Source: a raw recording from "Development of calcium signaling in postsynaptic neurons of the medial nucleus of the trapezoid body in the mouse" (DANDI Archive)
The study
The medial nucleus of the trapezoid body (MNTB) is an auditory brainstem relay of glycinergic neurons, each driven by a giant glutamatergic synapse, the calyx of Held. The authors image calcium in slices from mice aged one day to three weeks, spanning hearing onset (about day 12), while giving receptor agonists or trains of electrical stimuli.

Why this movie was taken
It is one of many recordings across ages and agonists; it may be uneventful. AMPA, an agonist of AMPA-type glutamate receptors, is applied to a slice from a female mouse at postnatal day 21; time and dose are not stored. Widefield GCaMP fluorescence brightens as calcium rises. Left: fluorescence, fixed contrast, not bleach-corrected. Right: smoothed dF/F against the first 40 s, with a rough regional bleaching correction using the last 40 s (black -4.7%, dark grey no change, white +14.1%); slow or late changes there are therefore uncertain. Paired light and dark edges suggest movement, slowly darkening cells may be bleaching, and horizontal bands or uniform shifts may be optical. No motion correction. Every second raw frame, 100 frames over 0 to 595.1 s (about 6 s apart), pixels binned 4x4. Scale not recorded; orientation may be altered.

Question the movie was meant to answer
Does calcium in MNTB neurons at this age change during AMPA application, and if so, when and in which cells?

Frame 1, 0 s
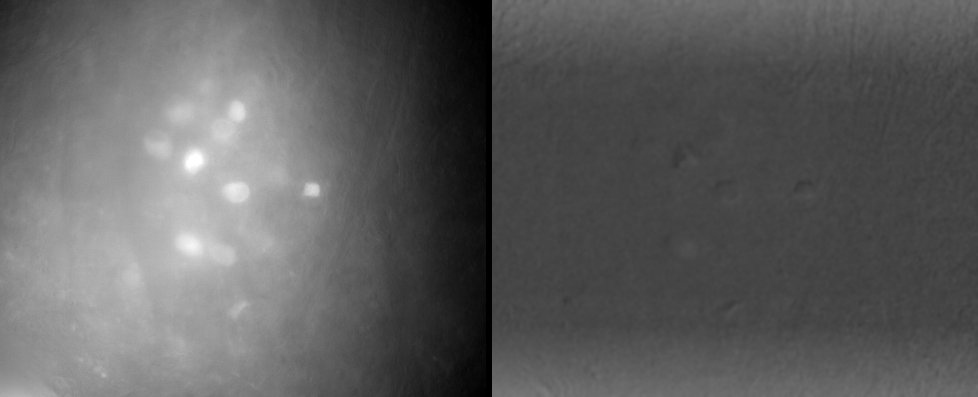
The filmed cells are principal neurons of the MNTB, glycinergic relay cells with rounded somata that turn input from the opposite ear into precisely timed inhibition for other auditory brainstem nuclei. In the intact circuit each soma is gripped by a calyx of Held, whose glutamate opens fast AMPA receptors. Bath AMPA bypasses the calyx and tests the postsynaptic side directly. Calcium could enter through any AMPA receptors lacking GluA2, or through voltage-gated channels opened by depolarisation, while buffers, pumps and exchangers oppose the rise. In other work, MNTB neurons at this hearing age carry strong low-voltage-activated potassium currents that limit repetitive firing, so a small or brief response would be plausible, as would receptor desensitisation.

At present the neurons appear to be at rest. About a dozen GCaMP-labelled somata stand out from diffuse neuropil and out-of-focus fluorescence, yet none shows a clear dF/F rise. Paired edges around several somata fit a slight tissue shift rather than calcium entry. The brightest cells need not hold the most calcium: GCaMP expression and depth also set brightness, although high resting calcium in a stressed cell cannot be excluded. This quiet state is the baseline for judging any AMPA response.

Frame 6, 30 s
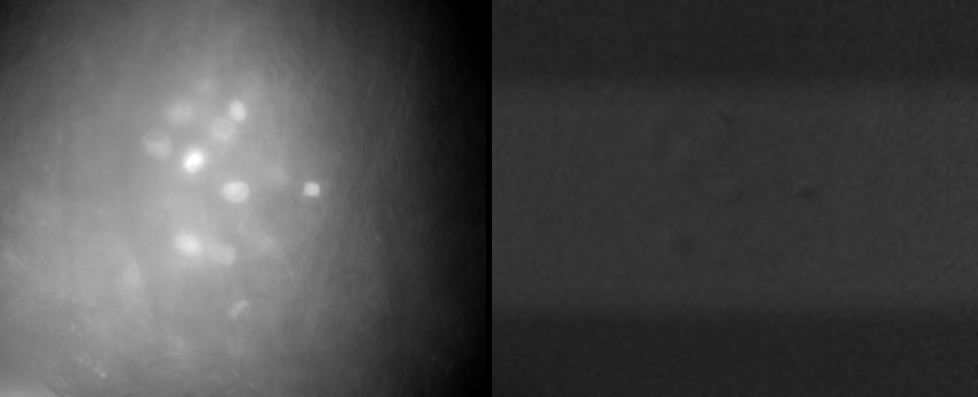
The MNTB neurons stay at rest through the first 30 s: no soma brightens above its own baseline, singly or together, so calcium entry and removal appear balanced and there is no sign yet of AMPA reaching the cells. This stretch lies inside the reference period, so it can show the absence of a clear transient but not the absolute calcium level. Brief spike-driven transients could also fall between samples 6 s apart.

One of the larger bright somata goes from faintly above to faintly below its reference, which fits slight bleaching or focus drift better than calcium extrusion. The full-width bands flicker across cells and neuropil alike, so they are optical.

One soma in the upper cluster has a slightly dimmer centre and a brighter rim, probably GCaMP kept out of the nucleus. The evenly filled bright cells may have indicator in the nucleus. In other slices such GCaMP-filled neurons are often injured and do not join evoked activity [PMC11232372], but strong expression or blur could produce the same look.

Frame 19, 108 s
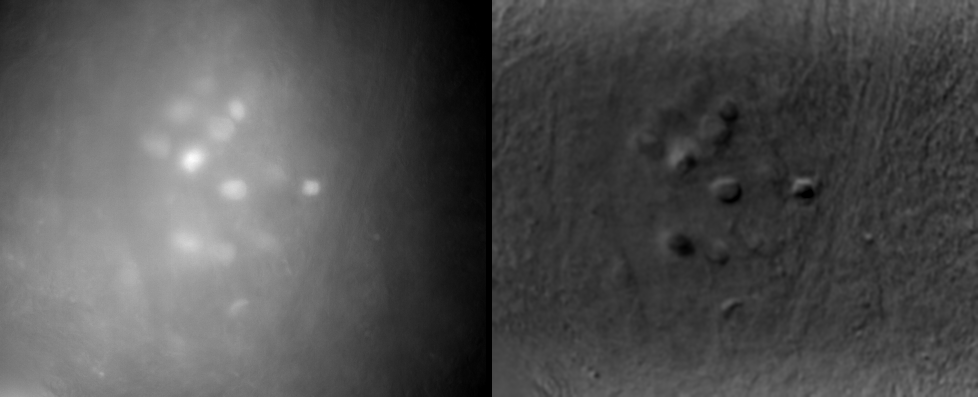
The MNTB neurons still show no convincing calcium rise; what changes is the position and focus of the slice. From about 42 s to 108 s, paired light and dark edges strengthen steadily, with the light edge on the same side of most somata. The surrounding tissue, including streaks that are probably fibre bundles, gains similar relief, so the tissue is moving together. Calcium entry through AMPA receptors or voltage-gated channels should instead brighten whole somata.

The somata also blur, and the ring-like cell loses its dimmer centre, so the slice is probably shifting in depth too. A perfusion change or slow slice relaxation could cause this; swelling of depolarised cells is possible but untested. The pale halo beside the brightest soma fits blur and displacement, though a small rise there cannot be excluded.

The large soma in the lower group darkens more evenly, probably through defocus or bleaching rather than calcium extrusion. Either could mask a weak AMPA response.

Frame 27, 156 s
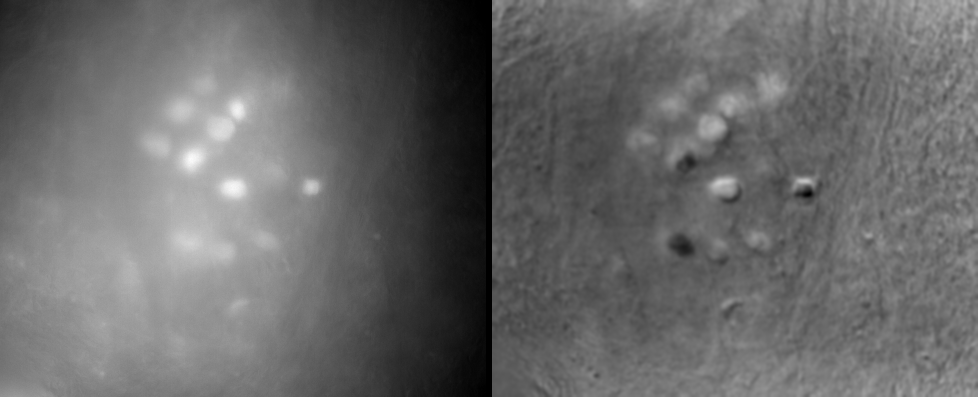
Many of the MNTB neurons now take on calcium together, the first convincing response in this movie. They are still quiet at 144 s, but by 150 s somata in the upper cluster, the central soma and the smaller somata of the lower group have all gained against their surroundings, including a cell at the cluster's upper edge that was barely visible before. By 156 s most are brighter still. Onset therefore falls within one 6 s sample across the field. The slice's displacement relief hardly changes, so movement cannot explain this. The surrounding tissue starts to brighten in the same sample, which fits calcium in neuropil and out-of-focus cells plus scattered light, though an optical share cannot be excluded.

This near-common onset suggests that AMPA has reached the slice, although its timing is not stored. AMPA-evoked depolarisation probably opens voltage-gated calcium channels, with possible entry through the receptors themselves; network drive is less likely but untested.

The brightest cluster soma and the large lower soma show no clear rise, and may be unresponsive, unhealthy or masked by bleaching and defocus. The isolated lateral soma gains a little once its displacement is allowed for.

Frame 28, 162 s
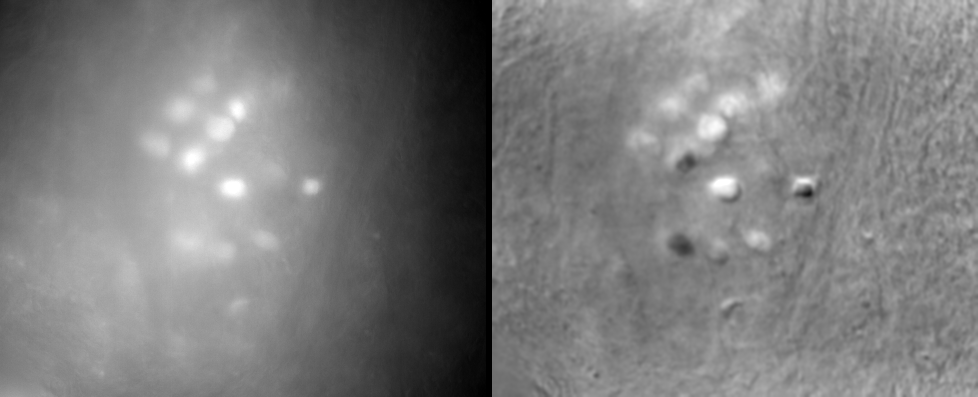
Calcium is still building in the neurons that began responding by 150 s, so entry continues to outpace buffering and extrusion. The central soma and the large responsive soma in the upper cluster gain most, their neighbours rise less, and the lower responder farther from the large dark soma now stands out more clearly. The tissue between and around the cells brightens as well. Its smooth climb differs from the earlier one-sample flickers, so neuropil, out-of-focus cells and scattered light are likelier sources than optical drift alone. The responding somata still gain against it.

A climb over at least 12 s fits AMPA washing in and holding cells depolarised better than one brief spike-driven transient. Receptor desensitisation has evidently not ended the response, though continuing calcium-channel entry or slow clearance could also shape it. Unequal rises may reflect drug access, depth, GCaMP level or channel complement. The lower responder beside the large dark soma has even slipped back a little against its surroundings since 150 s.

The brightest cluster soma and large lower soma still lack a clear rise, while the isolated lateral soma shows a small one. The central soma responds despite its high resting brightness, so brightness alone does not imply indicator saturation.

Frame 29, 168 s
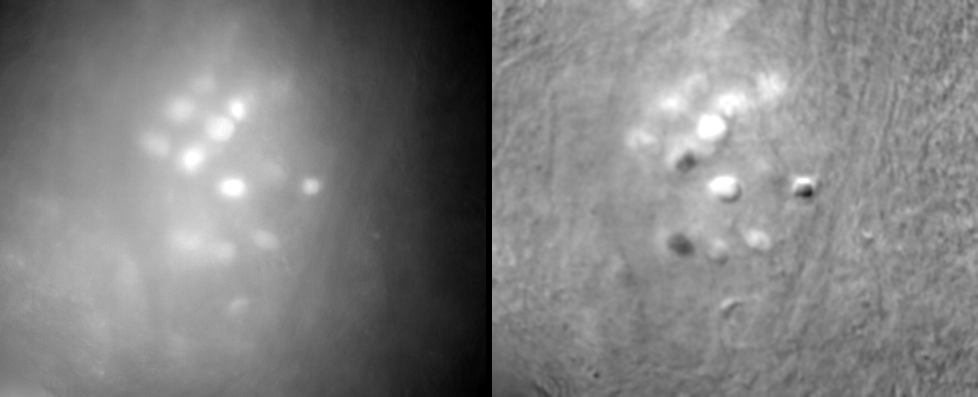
Calcium stays high in the responding MNTB neurons, but the somata's own gain has levelled off: the extra brightness at this step is shared with the surrounding tissue. The large responsive soma in the upper cluster reaches the top of the dF/F display, joining part of the central soma, so display brightness no longer ranks them. Against nearby tissue, the large responder and the lower responder farther from the large dark soma are about level with 162 s, and the cluster's dimmer cells are level or slightly lower. The broad lift keeps growing smoothly, as calcium in neuropil, out-of-focus cells and scattered light would make it, although a slow optical contribution remains possible.

A response lasting at least 18 s fits continued AMPA exposure, with entry roughly matching buffering and extrusion. Slow clearance could also prolong it.

The brightest cluster soma and the large lower soma become only slightly less dark, in step with their surroundings, so they have not clearly joined. The isolated lateral soma keeps its small gain. No new responder appears.

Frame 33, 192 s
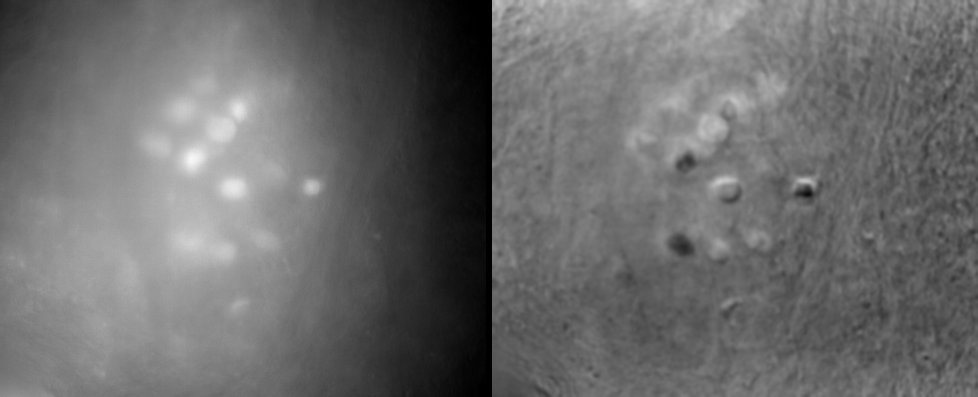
Calcium is now falling in the neurons that responded, so removal outpaces entry. Most somata already lose a little against their surroundings by 174 s, while the tissue-wide signal is still at its peak, and both then fall quickly from 180 s through 192 s. By 192 s the main responders have lost roughly half to two thirds of their extra contrast. The slice slides about a fourteenth of a soma diameter between 144 and 174 s and moves partly back by 192 s, but the loss persists when cells are followed through that movement.

Recovery is broadly similar among the main responders. The small bright soma beside the large upper-cluster responder and the central soma look greyer mainly because both had faded before the response. The lower responder beside the large dark soma differs: after its early gain it peaks only at 174 to 180 s, perhaps through later drug access or a second phase of entry.

The rise is thus transient, weakening my earlier suggestion of sustained depolarisation. AMPA may be washing out, or receptor desensitisation or calcium-channel inactivation may be reducing entry while pumps, exchangers and possibly mitochondria clear calcium; this recording cannot separate these. The surrounding lift fades smoothly with the response, as a neuropil or scattered-light signal would.

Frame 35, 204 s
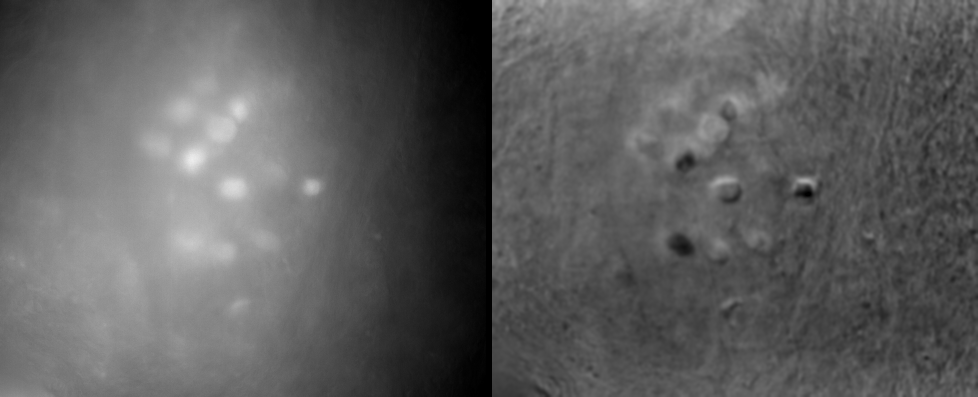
Calcium is still falling in the neurons that responded, in ever smaller steps, and about a fifth to a third of the rise is left at 204 s. The large responder in the upper cluster fades a little at each step yet stays lighter than the tissue around it. The two lower responders have almost merged with their surroundings, and the centre of the central soma is close to the surrounding level, leaving mainly displacement edges. Tissue and somata dim together.

The shrinking steps need no separate slow phase. In the main responders the decline so far is compatible with one roughly exponential clearance lasting some tens of seconds, as expected when pumps and exchangers work on a falling load; mitochondrial release or weak entry through leftover AMPA is possible but not required. GCaMP typically unbinds calcium within seconds, so indicator kinetics alone should not explain it.

The small soma beside the large responder now sits darker than nearby tissue, although it still keeps some of its gain over its level just before the response. Its darkness therefore reflects earlier bleaching or defocus, not calcium below rest. No new responder appears.

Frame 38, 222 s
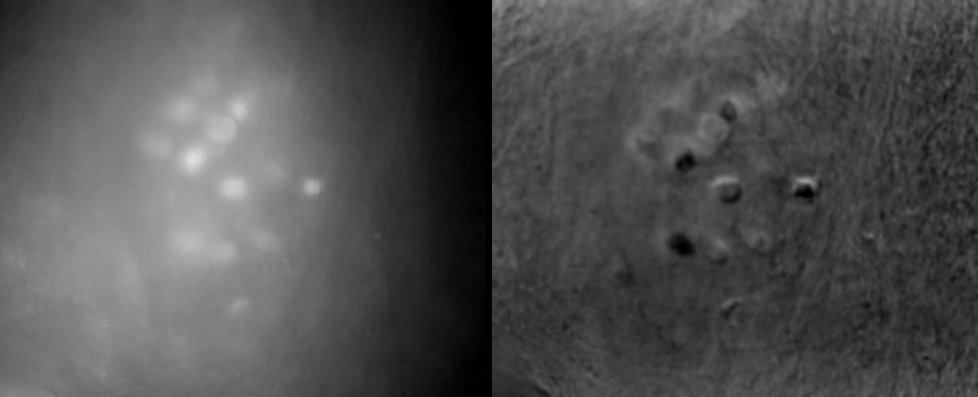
The responding MNTB neurons are close to their pre-response state, with only a small calcium residue probably still being cleared. The large responder in the upper cluster keeps dimming gradually through 222 s, yet remains slightly lighter than nearby tissue. Most of what it loses now is shared with the whole field, so its own recovery has nearly levelled off. Its rim stays a little lighter than its centre, which could mean calcium lingers in the cytoplasm around the nucleus, but defocus or slight cell swelling would look similar.

The central soma's interior is now somewhat darker than its surroundings, and the non-responding brightest cluster soma and large lower soma also darken further. Bleaching or defocus explains this shared trend better than calcium falling below rest, and it could hide a weak remaining elevation in any cell. The displacement edges persist and no second rise appears, so nothing here indicates renewed AMPA-driven entry.

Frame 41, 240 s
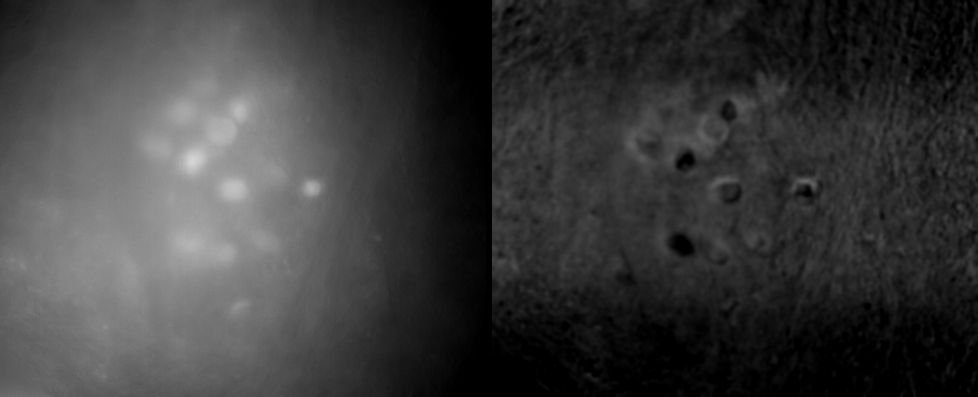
The MNTB neurons are essentially back at rest, with no renewed calcium entry up to 240 s. The large responder in the upper cluster keeps only a faint elevation over nearby tissue, mostly at its rim, and loses little more of it. Its remaining calcium load is therefore small, or the rim is mainly defocus, as may also be true of the similar pale border around the cell at the cluster's lateral edge. The dimming at 228 and 240 s spans cells and neuropil in broad bands and lifts at 234 s, so it is optical rather than calcium being cleared.

The brightest cluster soma and the large lower soma stay dark whether the field is bright or dim, consistent with bleaching or defocus. The isolated lateral soma has weaker paired edges by 240 s, even though the field is darker, so the slice may have shifted slightly; its calcium need not have changed.

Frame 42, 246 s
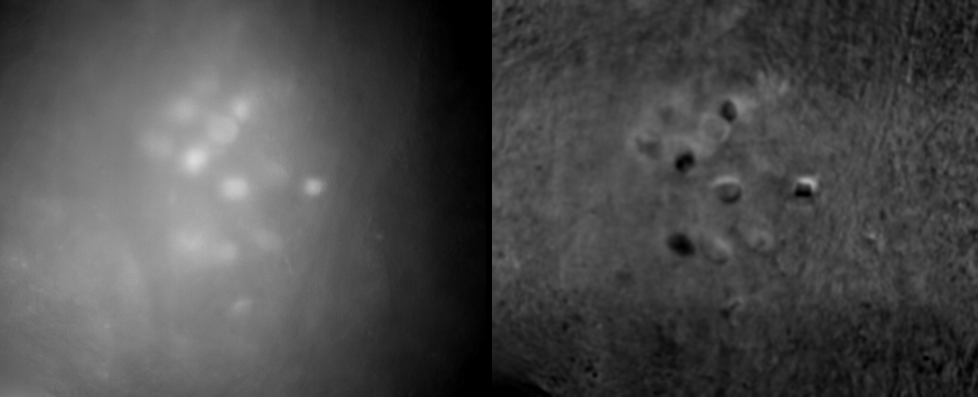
The MNTB neurons remain at rest: no soma gains calcium on its own between 240 and 246 s. The brightening spans cells, neuropil and the cell-poor margins together, so it is probably another optical lift rather than a second AMPA response. The two lower responders look slightly paler, but no more than this lift and a small tissue shift could produce.

The slice has moved again. The somata are displaced together by nearly a tenth of a soma diameter, and the isolated lateral soma regains a strong light edge opposite a dark one, so its weaker edges at 240 s were a brief change of position. In another slice of this age given AMPA, the tissue also jumps between 234 and 246 s, so a scheduled disturbance such as a solution change is plausible, though none is recorded.

The pale rim of the large upper-cluster responder thins on one side and persists as a crescent on the other, just as the tissue shifts sideways. Calcium lingering around the nucleus should not redistribute with slice position, so the rim is probably mostly displacement or defocus, and recovery looks nearly complete.

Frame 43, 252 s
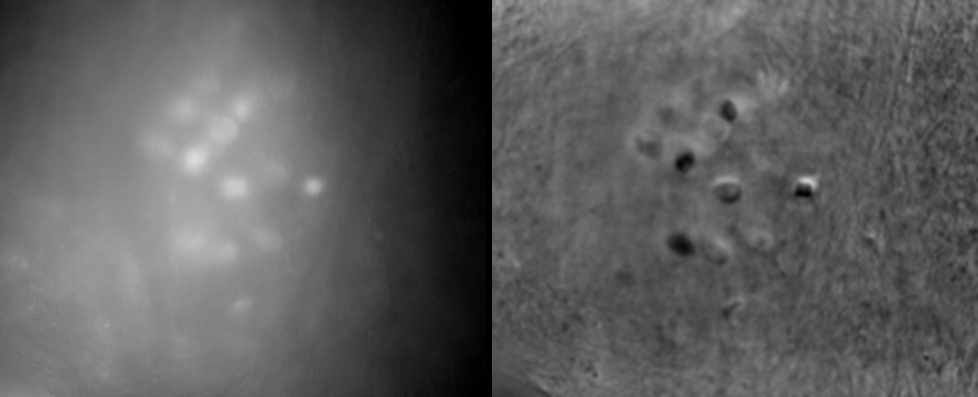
The MNTB neurons stay at rest, with no soma gaining calcium on its own between 246 and 252 s. The brightening is strongest in the cell-poor tissue along the slice margins and weak or absent in the somata. AMPA-driven entry should do the opposite and favour the cell bodies, so this lift is most likely optical, although a small neuropil contribution cannot be excluded.

The large upper-cluster responder now nearly matches the tissue around it. Much of that lost contrast comes from the brighter surroundings, so it is weak evidence for further calcium clearance, but it fits a recovery that is complete or nearly so. The central soma and the two lower responders also show no second rise.

The isolated lateral soma keeps its paired edges, so the slice stays close to its shifted position, but the image softens slightly. That loss of focus probably explains why the brightest cluster soma, the small former responder and the large lower soma darken against their surroundings. None gives a sign of a delayed response.

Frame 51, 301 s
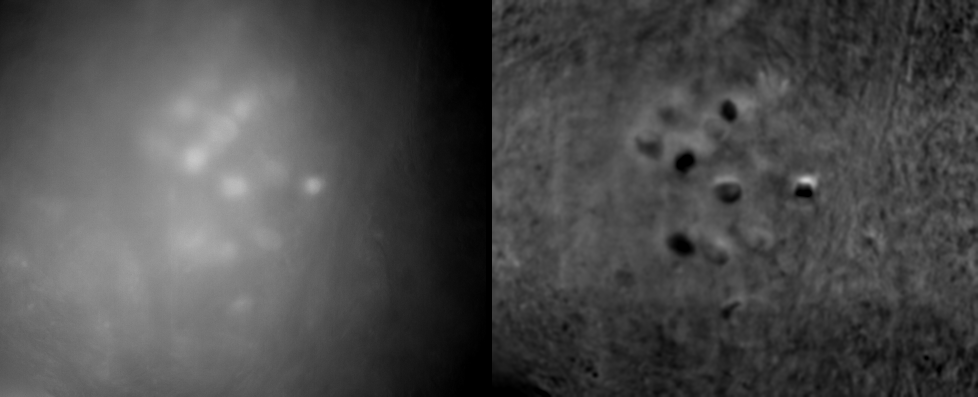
The MNTB neurons stay at rest from 252 to 301 s, with no second calcium rise and no late responder. The large upper-cluster responder stays close to the level of nearby tissue, and the central soma and two lower responders show no whole-cell brightening. Calcium entry and removal therefore appear balanced again, consistent with AMPA having washed out or with lasting receptor desensitisation. The dimming at 270, 277 and 301 s crosses cells and neuropil in broad bands and partly reverses at 283 s, so it is optical.

A faint pale border around the large responder persists almost unchanged. Its stability fits defocus, displacement or slight swelling better than calcium still being cleared.

Nearly every soma fades against its surroundings, most by about a seventh to a fifth, whether or not it responded earlier. The brightest cluster soma, the large lower soma and the small former responder show it most. Gradual bleaching or defocus is the likelier cause, and could conceal small calcium changes in these cells.

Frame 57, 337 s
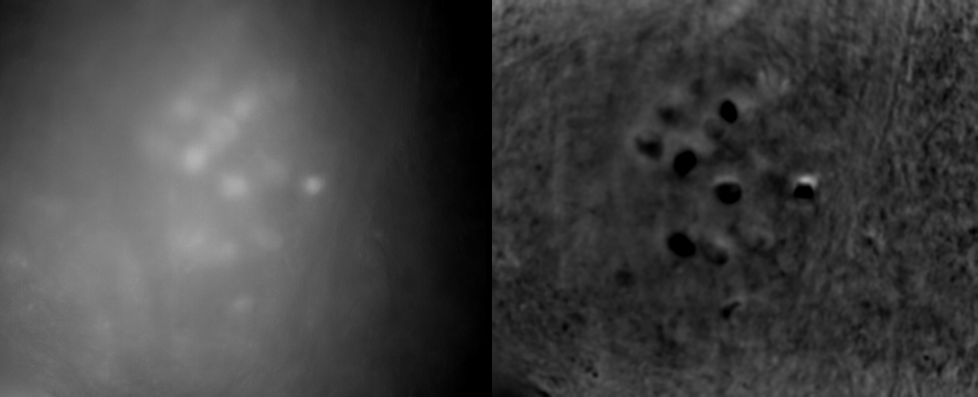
The MNTB neurons show no renewed calcium entry from 301 to 337 s. No soma brightens on its own, and the lift at 307 s and the dimming by 337 s extend across cells and neuropil, so they are mainly optical. The large upper-cluster responder slips from about the level of nearby tissue to slightly below it, with no second rise.

The slower change is a loss of signal in most somata relative to their surroundings. The central soma, a former responder, darkens through most of its interior, and the cell at the cluster's lateral edge darkens more modestly. A calcium undershoot after the AMPA response is conceivable, but the brightest cluster soma and the large lower soma, which never clearly responded, lose about as much of their contrast as the former responders, roughly a tenth. A cause unrelated to the response is therefore likelier, probably GCaMP bleaching that the regional correction misses in individual cells, or defocus. This drift could hide a weak late response, but a rise as large as the one that began by 150 s should still be visible.

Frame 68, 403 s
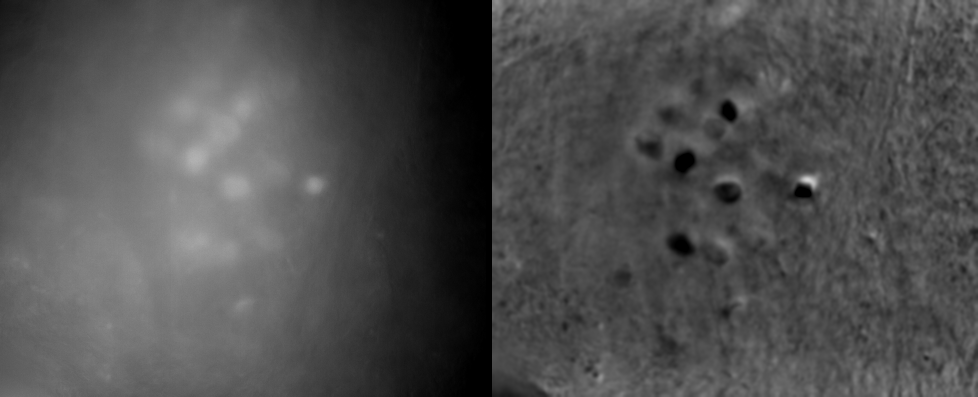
The MNTB neurons show no convincing second calcium response between 337 and 403 s. They change little through 391 s. From 397 to 403 s the somata and the cell-poor tissue brighten together, so this late lift is mainly optical. The slice also slides sideways from about 379 s: the somata move together, and the isolated lateral soma's light edge swings round to a new side.

The central soma's interior becomes less dark by 403 s, and the lower responder beside the large dark soma loses much of its dark edge. Both responded earlier, so a little renewed calcium entry is conceivable, but coming with the field-wide lift and the shift, these changes are better explained optically. When the movement is followed, the central soma regains hardly any contrast against its surroundings, so its earlier loss has not reversed and still fits bleaching or defocus.

The large upper-cluster responder shows no whole-cell rise, so its recovery still looks essentially complete, with no evidence of another AMPA-driven response.

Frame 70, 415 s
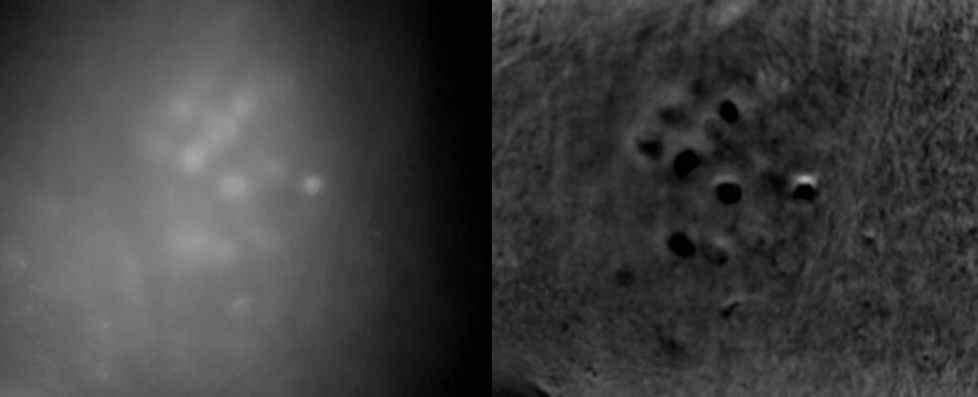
The MNTB neurons remain without a second calcium response from 403 to 415 s. Brightness barely changes through 409 s, although the slice has already begun to slide back; then by 415 s cells, neuropil and cell-poor tissue all darken together in one 6 s step. Calcium removal would need a raised level to clear and should be strongest in the cells, so this drop is mainly optical.

The central soma's interior goes dark again, and the lower responder beside the large dark soma regains its dark edge. Both lose what they gained at 403 s just as the field dims and the slice completes a shift of about a tenth of a soma diameter, turning the isolated lateral soma's light edge slightly. That reversal makes the renewed calcium entry I left open at 403 s less likely, though a very small change in either cell cannot be ruled out.

The large upper-cluster responder dims with its surroundings and shows no whole-cell rise, so its recovery still looks complete.

